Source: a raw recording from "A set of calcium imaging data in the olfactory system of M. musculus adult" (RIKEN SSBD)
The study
The authors use in vivo two-photon GCaMP imaging at several levels of the adult mouse olfactory system, from sensory neurons to mitral/tufted cells, to compare activity during nasal airflow and during odors at several dilutions.

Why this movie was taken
It is one trial of a concentration series with octylamine, 'Pna' (probably phenethylamine) and no-odor blanks; here Pna at 1:900 (name and dilution inferred from the file label). The mouse is living and tracheotomized, with artificial sniffing, one cycle per 0.6 s (inferred). GCaMP3 (brighter when calcium rises) reports mitral/tufted cells, inferred to be their dendrites in glomeruli. Both panels show the same 509 x 24 µm strip, 0.66 µm per pixel. Top: fluorescence, gray. Bottom: dF/F against the mean of 48-53 s; black no change, red +30%, yellow +80%, white +150% or more, blue -25%, cyan -50%. 207 frames, 0.106 s apart, each the mean of 3 scans, cover 48.0-69.8 s of a 73 s recording. Odor onset, about 55 s, is inferred, not recorded; its end is unknown. The dF/F is blurred (4 µm); no motion or bleaching correction.

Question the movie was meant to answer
Does fluorescence in the strip change around the inferred odor time, and if so where, in which direction and for how long? Is there any modulation at the sniff rhythm?

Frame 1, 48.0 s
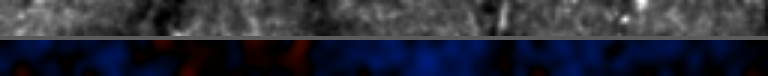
Mitral and tufted cells are the output neurons of the olfactory bulb. Each normally sends one apical dendrite into a single glomerulus, where its tuft receives glutamate from sensory axons sharing one odorant receptor, while periglomerular and short-axon cells inhibit and coordinate the circuit. GCaMP3 reports calcium entering these dendrites through synaptic receptors and voltage-gated channels, so it follows spiking only indirectly and with a lag. The strip probably crosses several glomeruli: finely textured neuropil alternates with darker gaps that could be vessels or unlabelled periglomerular tissue.

Because the mouse breathes through a tracheotomy, nasal airflow is set by the artificial sniff. In other work, airflow alone can drive sensory neurons mechanically and pace mitral/tufted activity. The trial asks what a probable amine odor adds: excitation in some glomeruli, inhibition in others, or little change.

About 7 s before the inferred odor onset, the dendrites are at baseline. Calcium signal across much of the strip sits slightly below its 48–53 s mean, with a few patches left of centre slightly above it. This could be a quiet sniff phase, spontaneous fluctuation, slight movement or noise, and one frame cannot separate these. No glomerulus shows strong activation.

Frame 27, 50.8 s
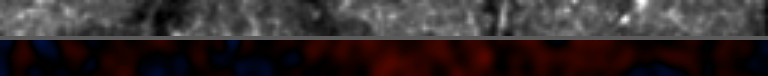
Before the inferred odor onset, airflow already paces the mitral/tufted dendrites: each sniff brings a small, reversible rise in calcium signal and no unit holds a lasting change. Central neuropil peaks near 48.3, 49.0, 49.5, 50.1 and 50.8 s, five crests about 0.6 s apart at up to +8%, with troughs near −7%. A steady cycle of this length fits the artificial sniff rather than a slower fluctuation. Sensory neurons probably deliver it, since moving air without odor locks their activity to the sniff in other work, partly through mechanosensation [PMC7378796].

The glomeruli do not share one phase. Far-right neuropil crests slightly before the center, and neuropil between the two darker gaps left of centre lags the center by about 0.15 s, so at 50.3 s it is raised while its neighbours to the right are already low. Different sensory-input timing or local inhibition could set this order. It argues against a uniform brightness change or one shared focus shift, and landmarks move by well under a micrometre, though slight movement could still add to the signal.

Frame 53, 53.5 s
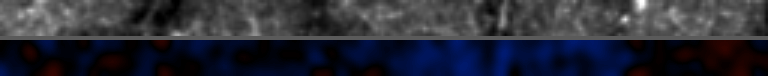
With the inferred odor onset still about 1.5 s away, the sniff rhythm continues in the mitral/tufted dendrites, and no glomerulus holds a rise or fall. The central neuropil crests near 51.3, 51.8, 52.4 and 53.1 s at about +6 to +8%, and the low at 53.5 s is the trough between two sniffs. Neuropil between the two darker gaps crests later each time, near 51.5, 52.0, 52.7 and 53.3 s, so it is raised at 52.1 s while tissue to its right is low.

The repeated order strengthens the idea that airflow drives different glomeruli at different sniff phases, perhaps through differing sensory input or local inhibition. A no-odor trial of the same strip shows the same order, so it belongs to the resting circuit. Coupling is not equally reliable everywhere: neuropil between the thin process and the bright spots skips a clear crest near 51.3 s, staying about 3–5% low, and follows again by 52.4 s.

The thin bright process swings more than its surroundings, from about +15% at 51.9 s to −9% at 53.5 s. Its dim flanks make it sensitive to slight movement, so this swing says little about calcium.

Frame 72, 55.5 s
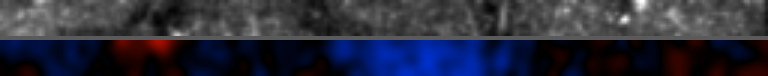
Soon after the inferred odor onset, the dendrites of the central glomerulus, or group of glomeruli, begin to lose calcium signal, the first candidate odor response in this trial. The central neuropil, between the second dark gap and the thin bright process, still crests normally at 53.7, 54.3 and 54.9 s. It falls to an ordinary trough by 55.2 s but then keeps falling, to about −14% at 55.5 s, when the next sniff crest was due. Neuropil beyond the process makes that crest, weakly, and is near baseline at 55.5 s, so the whole strip is not simply dimming.

The airflow-driven input to these tufts is failing or being opposed. Odor could reduce glutamate from sensory axons or external tufted cells, or recruit periglomerular and short-axon inhibition. In other work, suppressed mitral/tufted calcium was nearly always accompanied by suppressed glutamate input, with little evidence for lateral inhibition [PMC8059884]. A no-odor trial of the same strip also loses central calcium at this time, less deeply, so residual odor or a flow change at the valve may contribute.

The small rise at the left dark gap could be local excitation or movement, exaggerated by low baseline fluorescence.

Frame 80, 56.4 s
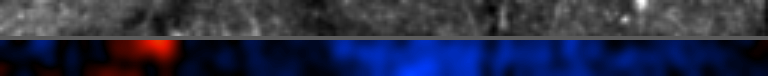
The central glomerulus, or group of glomeruli, now holds its calcium loss, and its sniff rhythm nearly vanishes. Its dendrites stay at about −14 to −17% from 55.5 to 56.4 s, about one and a half sniff cycles, and the swings of roughly 6% either way shrink to about 2%. Losing the mean and the rhythm together suggests that the tufts were being excited by airflow and that most of this drive is now removed or blocked. The displayed change understates the loss, because detector offset was not subtracted. The suppressed area keeps its limits near the second dark gap and the thin process, while landmarks stay in place, arguing against sideways movement. A no-odor trial of the same strip shows a shallower loss at this time, with clear sniff swings surviving, so the near-complete loss of rhythm is what this odor trial adds.

Beyond the process, the neuropil falls more weakly: near baseline at 55.6 s, about −5% at 55.8 s, recovered at its far end by 56.0 s, lower again at 56.4 s. The two lows are 0.6 s apart, so a sniff rhythm rides on mild suppression here.

The rise at the left dark gap persists, locally about 35–40%. It could be local excitation, though slow displacement over dim tissue remains possible.

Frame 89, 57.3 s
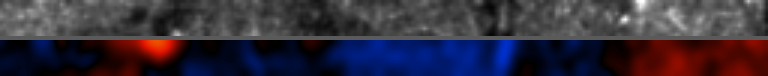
The far-right glomerulus, beyond the small bright spots, switches from slight calcium loss to excitation. Its dendrites are still just below baseline at 56.5 s, reach about +12% at 56.7 s, relax to about +3% by 57.0 s, then rise again to +12% by 57.2–57.3 s. These crests exceed the 5–8% seen before onset, and their 0.5–0.6 s spacing suggests odor-driven sensory input arriving with each sniff, with GCaMP3 smoothing the decay between bursts. Two cycles are suggestive, not proof. Fine processes there brighten in place while the central tufts stay between about −11 and −17%, so a shared brightness artefact is unlikely.

The excitation stops sharply at the bright spots, and neuropil between them and the thin process stays weakly low, near baseline by 57.3 s. I earlier treated everything beyond the process as one region under mild suppression; it now looks like at least two units. Because central suppression began about 1 s earlier, this glomerulus's visible excitation cannot have started it.

The left-gap rise persists without clear pulsing, so its origin remains open.

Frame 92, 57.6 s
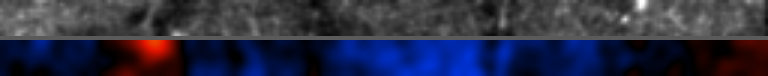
The far-right glomerulus loses its excitation between sniffs instead of sustaining it. Its dendrites drop from about +12% at 57.3 s to half that at 57.4 s and are near baseline by 57.5–57.6 s, with a weak rise left only at the far end. The previous low, at 57.0 s, was 0.6 s before this one, so sniff-locked bursts of sensory input now have more support.

The suppressed tufts dip in the same phase. The central glomerulus slips from about −11 to −15%, and neuropil between the thin process and the bright spots goes from near baseline to about −7%. Airflow probably still drives both weakly, riding on suppression in one and excitation in the other.

The fall is quick for GCaMP3 and shared across units, so sniff-linked focus movement may add a little to it. It cannot account for the whole rhythm: landmarks hold position, and before onset the same units crested in a staggered order that one shared shift would not produce. The left-gap rise persists without following this dip.

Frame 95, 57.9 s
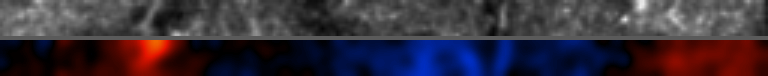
The far-right glomerulus fires a third burst of calcium entry, one sniff after the last. Its dendrites climb from near baseline at 57.6 s through a weak rise at 57.7 s to about +12% by 57.9 s, again stopping sharply at the bright spots. Rises around 56.7, 57.3 and 57.9 s make sniff-paced, probably odor-driven, sensory input the best explanation.

The central tufts stay suppressed. They are still at their lowest, about −16%, at 57.7 s, when the far-right dendrites are already rising, and ease to −11% by 57.9 s, mainly toward the second dark gap. This lag weakens the shared focus artefact I considered at 57.6 s, though the units could also differ in their sensitivity to movement.

Neuropil between the two gaps returns to baseline by 57.9 s, but this is the crest of its sniff cycle. Its average has slipped about 4% below baseline since about 56.4 s, so it too is mildly suppressed. The left-gap signal strengthens and broadens onto a slanting process, climbing without clear sniff pulses; local excitation is likely, but movement remains possible.

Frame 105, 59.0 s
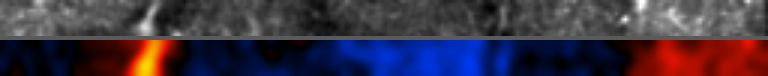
A discrete process in the left dark gap now carries the strongest rise in the strip. Its signal climbs from nearly +50% at 57.9 s to nearly +80% at 59.0 s, narrowing onto a slanting process that brightens and thickens at one end. Its steady ramp lacks the sniff pulses, so calcium is probably accumulating in one dendrite or small cell under sustained drive. The dim baseline inflates the change, and slow focus drift is not excluded. But landmarks stay in place, and the same process brightens in the other odor trials examined from this strip and not in the no-odor trial, which favors an odor-driven response.

The far-right glomerulus adds bursts near 58.5 and 59.0 s, with weak signal at 58.2–58.3 and 58.8 s. Five sniff-spaced rises make airflow-paced sensory input hard to doubt, and the latest reach about +18–20%, against +12% earlier, perhaps as calcium summates or odor drive builds.

The central tufts stay at about −16 to −18%, about 3.5 s into suppression, with almost no sniff ripple left. Neuropil between the two gaps remains about 4–6% low across two cycles, so mild suppression extends there.

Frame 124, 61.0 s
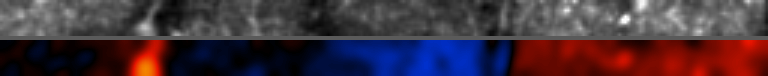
Excitation now recruits the neuropil between the thin process and the bright spots, which earlier looked mildly suppressed. Its dendrites rise to about +6% at 59.3 s, dip slightly below baseline at 59.6 and 60.1 s, then rise to about +10% by 60.5 s and +14% by 61.0 s. Excitatory drive is probably building slowly enough here to overcome the early suppression.

At 59.0–59.6 s this unit and the far-right glomerulus run nearly opposite within the sniff, supporting separate units with different timing. The far-right rhythm stays regular: it peaks near 59.1, 59.6, 60.3 and 60.9 s, falling to +5–9% between the first three and less deeply after 60.3 s, because the level between bursts rises. The last peak reaches about +23%, so each sniff now adds to calcium that has not fully cleared.

The left-gap process climbs locally to about +90–95% by 60.1 s, then falls to roughly +60%, fading in place. This suits a slow calcium transient better than one-way focus drift, though a reversible shift remains possible.

Central suppression persists at about −14 to −18%, about 5.5 s after it began, and is weakest toward the second dark gap.

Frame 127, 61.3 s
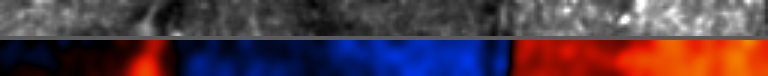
The far-right glomerulus fires its strongest burst of calcium entry so far. Its dendrites dip slightly at 61.1 s, reach about +30% at 61.2 s and nearly +45% by 61.3 s, about twice the earlier peaks, while its fine processes brighten in place. The timing fits the sniff pacing of the earlier bursts, so airflow still sets when calcium enters while something enlarges the response. Odor input may have built up, perhaps amplified by external tufted cells and glutamate spillover within the glomerulus. The opposite is also possible: octylamine trials of the same strip begin losing their strong excitation around this sniff, so odor may be ending and releasing this glomerulus from inhibition.

The neuropil between the thin process and the bright spots stays near +20%, so the surge stops at the bright spots, supporting two units.

The central tufts remain suppressed, at about −16%. Neuropil between the gaps falls to about −7%, but this is its usual sniff trough on a mildly lowered average, rather than a new inhibition triggered by the surge.

The left-gap process continues down to roughly +40%, consistent with a slow transient ending.

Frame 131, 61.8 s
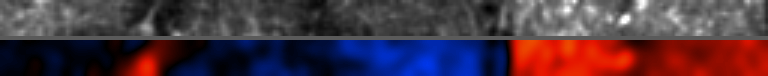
The two excited units now run in opposite directions. The far-right glomerulus holds its peak of about +45% until 61.4 s, then loses calcium to about +18% by 61.8 s. Meanwhile the dendrites between the thin process and the bright spots climb from about +20% to +33%, their strongest response yet, levelling off at 61.7–61.8 s. A shared focus shift would not readily produce this clean exchange, with its border at the bright spots. The units probably receive separate sensory inputs, peaking about 0.25 s apart within the sniff, because of different receptor affinities or local inhibition. One cycle cannot exclude a slower handover of activity.

The far-right fall is smooth, as expected if calcium entry largely stops and GCaMP3 decays.

Neuropil between the gaps eases nearly to baseline by 61.5 s, then dips again, so its earlier fall was sniff-scale modulation of mild suppression. The central tufts ease to about −12% at 61.4–61.5 s and return to −15% by 61.8 s. The left-gap process keeps declining, more slowly, to about +35%.

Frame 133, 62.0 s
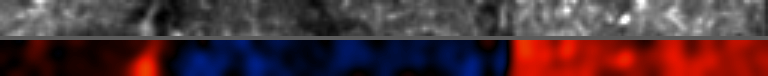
The central tufts regain much of their lost calcium signal, the largest easing since suppression began about 6.5 s ago. They remain near −20% through 61.9 s, then rise to roughly −5 to −10% by 62.0 s, with fine neuropil brightening in place. Lateral inhibition may be weakening, or a sniff-driven input may be breaking through it; one sample cannot tell release from a passing pulse. Neuropil between the gaps stays mildly low, so the whole bulb surface is not simply brightening, although a local focus shift remains possible.

The far-right glomerulus starts another rise, from about +15–20% to +25–30%, roughly one sniff after its 61.3–61.4 s peak, while dendrites between the thin process and the bright spots slip to about +30%. This second exchange supports differently timed sensory inputs over the slow handover I considered. Far-left neuropil also edges above baseline, so airflow may be lifting several units together. The left-gap process holds near +30–40%.

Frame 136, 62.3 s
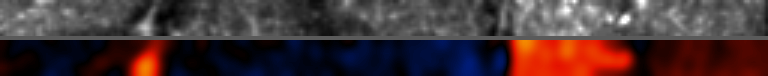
The two excited units swap again, one sniff after their last exchange. The far-right glomerulus passes a modest peak of about +22% at 62.0–62.1 s, then its dendrites lose calcium to about +8% by 62.3 s. Over the same interval, the dendrites between the thin process and the bright spots climb from about +25% to +34%, highest beside the process. The repeat favours separate inputs arriving at different sniff phases. Before odor these two units crested within about 0.1 s of each other, so the wider separation came with the response. Far-right peaks vary, so the large burst at 61.3 s did not begin a steady build-up.

The central tufts briefly rise just above baseline at 62.1 s, mainly midway between the second dark gap and the thin process, then slip to about −5% by 62.3 s. Their rise was therefore partly a sniff pulse, near the far-right peak. Stopping well above the earlier −16% suggests that whatever suppressed them is also weakening. Neuropil between the gaps eases close to baseline.

The left-gap process turns upward to about +50%, probably renewed calcium entry, though a focus shift remains possible.

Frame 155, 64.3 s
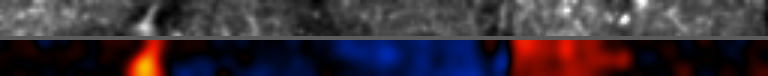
The central tufts regain a sniff rhythm while the far-right glomerulus loses its excitation. Central dendrites crest near baseline at 62.7, 63.3 and 63.9 s and dip to about −10% between, so airflow-paced input has returned on a slightly lowered average. The low near 64.2–64.3 s is one of these troughs rather than renewed suppression. Far-right dendrites pulse to about +12% at 62.6 s, +5% at 63.2 s and only +3% at 63.8 s. Fading odor, sensory adaptation or growing inhibition could explain the decline.

Dendrites between the thin process and the bright spots reach their strongest excitation, about +35–38% at 62.4, 62.9 and 63.5 s, with dips between to about +21–26%. Each crest follows the far-right pulse by about 0.25 s, which extends the evidence for different sniff phases. They slip to about +17% by 64.3 s. Octylamine trials of the same strip lose most of their excitation by about 62 s; if odor ended similarly here, this unit is mostly responding after it, as a late or offset response.

The left-gap process regains about +75% by 64.0 s, then dips slightly: a second slow rise. It recurs in other odor trials of this strip, so renewed calcium entry is likelier than focus drift.

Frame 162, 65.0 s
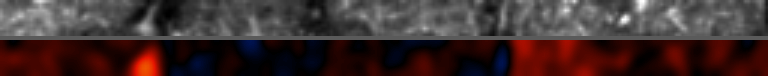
Sniff-paced input continues at low amplitude in the far-right glomerulus. Its dendrites rise to about +5% at 64.4 s, fall slightly below baseline at 64.7 s and reach +6% at 65.0 s, one sniff after the last rise. These swings are about the size seen before odor, so airflow alone may now supply the drive.

The central tufts follow nearly the same phase, slightly later: they ease to −3% by 64.5 s, return to −10% at 64.7–64.8 s, then recover to about +3% by 65.0 s. Continuing the rhythm of the earlier crests, they now rise just above baseline. Mild suppression may persist between airflow-driven pulses, though these troughs are only slightly deeper than those before odor.

Dendrites between the thin process and the bright spots peak oppositely, near +20% at 64.7 s, and hold about +12% by 65.0 s. Neuropil between the gaps is also slightly raised at 64.6–64.7 s, which argues against one shared focus shift.

The left-gap process declines slowly to about +45%, ending its second rise without clear sniff pulses.

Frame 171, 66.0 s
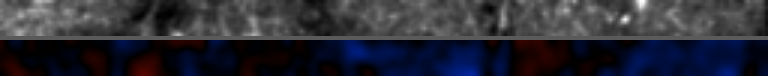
The odor-linked responses fade, leaving mainly a sniff rhythm around baseline. Central tufts fall to about −7% at 65.5 s, rise to +8% at 65.7 s, then fall again to −6% by 66.0 s. This is their highest crest since suppression began and about the size of a pre-odor crest, so sustained suppression has largely lifted and airflow drives these dendrites again.

The far-right glomerulus follows similar timing, slightly earlier, with lows near −5% and only a weak rise to +2% between. Its odor excitation has probably ended, leaving airflow-driven input.

Dendrites between the thin process and the bright spots hold about +13% at 65.4 s, while both neighbours are low, but reach only about +1% at 66.0 s, one sniff later. Fading odor, sensory adaptation or the end of a late response could explain this loss. Shared movement may add to the swings elsewhere, but not readily to that contrast.

The left-gap process declines steadily to about +10%, as a slow calcium transient or reversing focus drift would.

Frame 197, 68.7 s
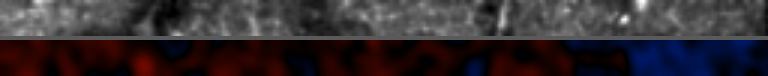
The odor-linked excitation has ended in both right-hand units, and airflow now paces the dendrites much as it did before odor. Central tufts crest near 66.3, 66.8, 67.5, 68.0 and 68.6 s, at about +1 to +8%, with troughs of about −4 to −9%. Crests and troughs match their pre-odor size, so little held suppression remains.

Far-right dendrites keep the rhythm but average about 3–4% below baseline, lowest at about −10% near 67.7 s. This suggests reduced input or mild inhibition after excitation. Bleaching probably explains only part of it, since a no-odor trial of the same strip drops less at this stage.

Dendrites between the thin process and the bright spots lose their last excitation: they reach about +5% at 66.4 s, fall to −4% by 66.9 s and afterwards make only small sniff crests near baseline. Those crests drift back toward the center's phase, so the delayed timing seen during excitation belonged to the response.

The left-gap process falls near baseline around 66.5 s, then makes a weaker third rise to about +20%. Late slow calcium entry would fit, but so would a small focus change.

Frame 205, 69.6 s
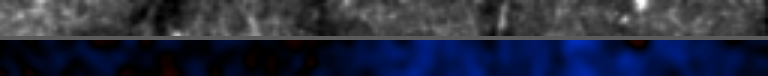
Airflow-paced input keeps driving the mitral/tufted dendrites. The central tufts crest at 68.6–68.7 and 69.3 s, at about +3 to +5%, with lows near −8% at 69.1 and 69.6 s. They return above baseline each sniff, which shows no held suppression.

The units are staggered as they were before odor. The far-right glomerulus is already low while the center is still raised at 68.7 s, and climbs closest to baseline around 69.2 s, just before the next central peak. Neuropil between the gaps lags instead, staying raised at 68.8 s and rising again at 69.4–69.5 s, when the center is falling. The far-right lead is about 0.1 s and the lag between the gaps about 0.13 s. Different sensory-input timing or local inhibition could explain this order, which one shared focus shift would not.

Dendrites between the thin process and the bright spots reach only about baseline at 69.3 s and end near −9%, perhaps from reduced drive. The left-gap process fades to baseline without sniff pulses, its origin unresolved.

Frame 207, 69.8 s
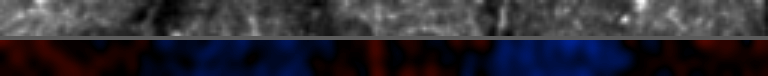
The glomeruli begin another sniff in the same staggered order, as expected if airflow-paced sensory input now drives them. Far-right dendrites recover first, from about −7% at 69.6 s to baseline at 69.7 s, while the central tufts are still low. The center follows at 69.8 s, reaching about +2%, roughly on time for the peak after 69.3 s. Far-left neuropil rises with it, but neuropil between the gaps stays near −4%, consistent with its later phase.

Dendrites between the thin process and the bright spots stay near −8%, with both borders sharp while their neighbors recover. This contrast favors local inhibition, reduced drive or simply a later sniff phase over bleaching.

Overall, the trial shows central suppression held for about 6.5 s, far-right pulses for about 6 s, and later excitation of the neighboring unit for about 5–6 s, over a sniff rhythm that precedes and outlasts them. A no-odor trial of the same strip has a shallower central loss over almost the same window and weak right-hand pulses, but little change at the left gap. The suppression is therefore not unique to this odor, while its depth, the large right-hand responses and the left-gap signal are tied to odor trials.

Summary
Mitral/tufted dendrites gather sensory-axon input within glomeruli, while local interneurons restrain it. GCaMP3 follows the resulting dendritic calcium with a lag. From 48 to about 55 s, the dendrites rose and fell by about 5% with every 0.6 s sniff, in a fixed staggered order. From 55.2–55.5 s, just after the inferred odor onset, central dendrites lost calcium and most of their sniff rhythm, and stayed near −14 to −18% until about 61.9 s. Their rhythm then returned.

The far-right glomerulus pulsed with each sniff from 56.7 s, surged to about +45% at 61.3–61.4 s, and faded to baseline-sized swings by about 63 s. Its neighbor, between the thin process and bright spots, began weakly low, became excited from about 60.4 s, peaked at about +35–38% between 62.4 and 63.5 s, and ended by about 66 s. Its excitation is mostly late, perhaps after odor ended. Reduced excitatory drive, inhibition or both could explain the suppression; the movie does not show the cells that would decide.

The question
Largely answered. Fluorescence clearly changes around the inferred odor time. It falls centrally for about 6.5 s, and rises in two right-hand units between about 56.7 and 66 s. The 57.3, 61.3 and 63.5 s frames show these opposite signs, against the weak pattern at 48.0 s.

Sniff modulation is clear: the neuropil units cycle at about 0.6 s before odor, and far-right rises at 56.7, 57.3 and 57.9 s and central highs at 68.7 and 69.3 s keep that spacing. It nearly vanishes in the center during suppression. Landmarks barely move and units differ in phase, so one shared movement does not explain it.

The odor link is only partly secure. A no-odor trial of the same strip shows a shallower central loss over almost the same window, with its rhythm preserved, plus weak right-hand pulses. Residual odor or a flow change may cause these. The large right-hand responses and left-gap signal exceed that control. There is still no recorded valve time, and this was one trial.

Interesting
1. Central suppression and right-hand excitation meet sharply at the thin process (61.3, 63.5 s), and suppression appears first. In other work, suppressed mitral/tufted calcium usually came with reduced glutamate input rather than lateral inhibition [PMC8059884]. I am confident of the contrast but not the mechanism. Imaging glutamate together with mitral/tufted dendrites, and blocking GABA receptors locally, would separate these.

2. The two excited units peak about 0.25 s apart (61.3–63.5 s), although they were within about 0.1 s before odor, and the offset disappears after the response. This suggests that odor input or inhibition shifts one unit's sniff phase. Averaging many trials by recorded sniff phase, then changing the sniff rate, would test whether the offset is a fixed delay or a fixed phase.

3. The left-gap process brightens slowly in two humps, locally about +95% at 60.1 s and +75% at 64.0 s, and lacks sniff pulses. It recurs in the other odor trials examined but not in the no-odor trial, so it is probably odor-driven. The second hump starts near 62 s, about when octylamine responses in this strip end, so it may be an offset response, as seen in juxtaglomerular neurons [PMC3578271]. Tissue shifting beside a vessel is less likely but not excluded. A calcium-independent red label and labeled vessels would tell.

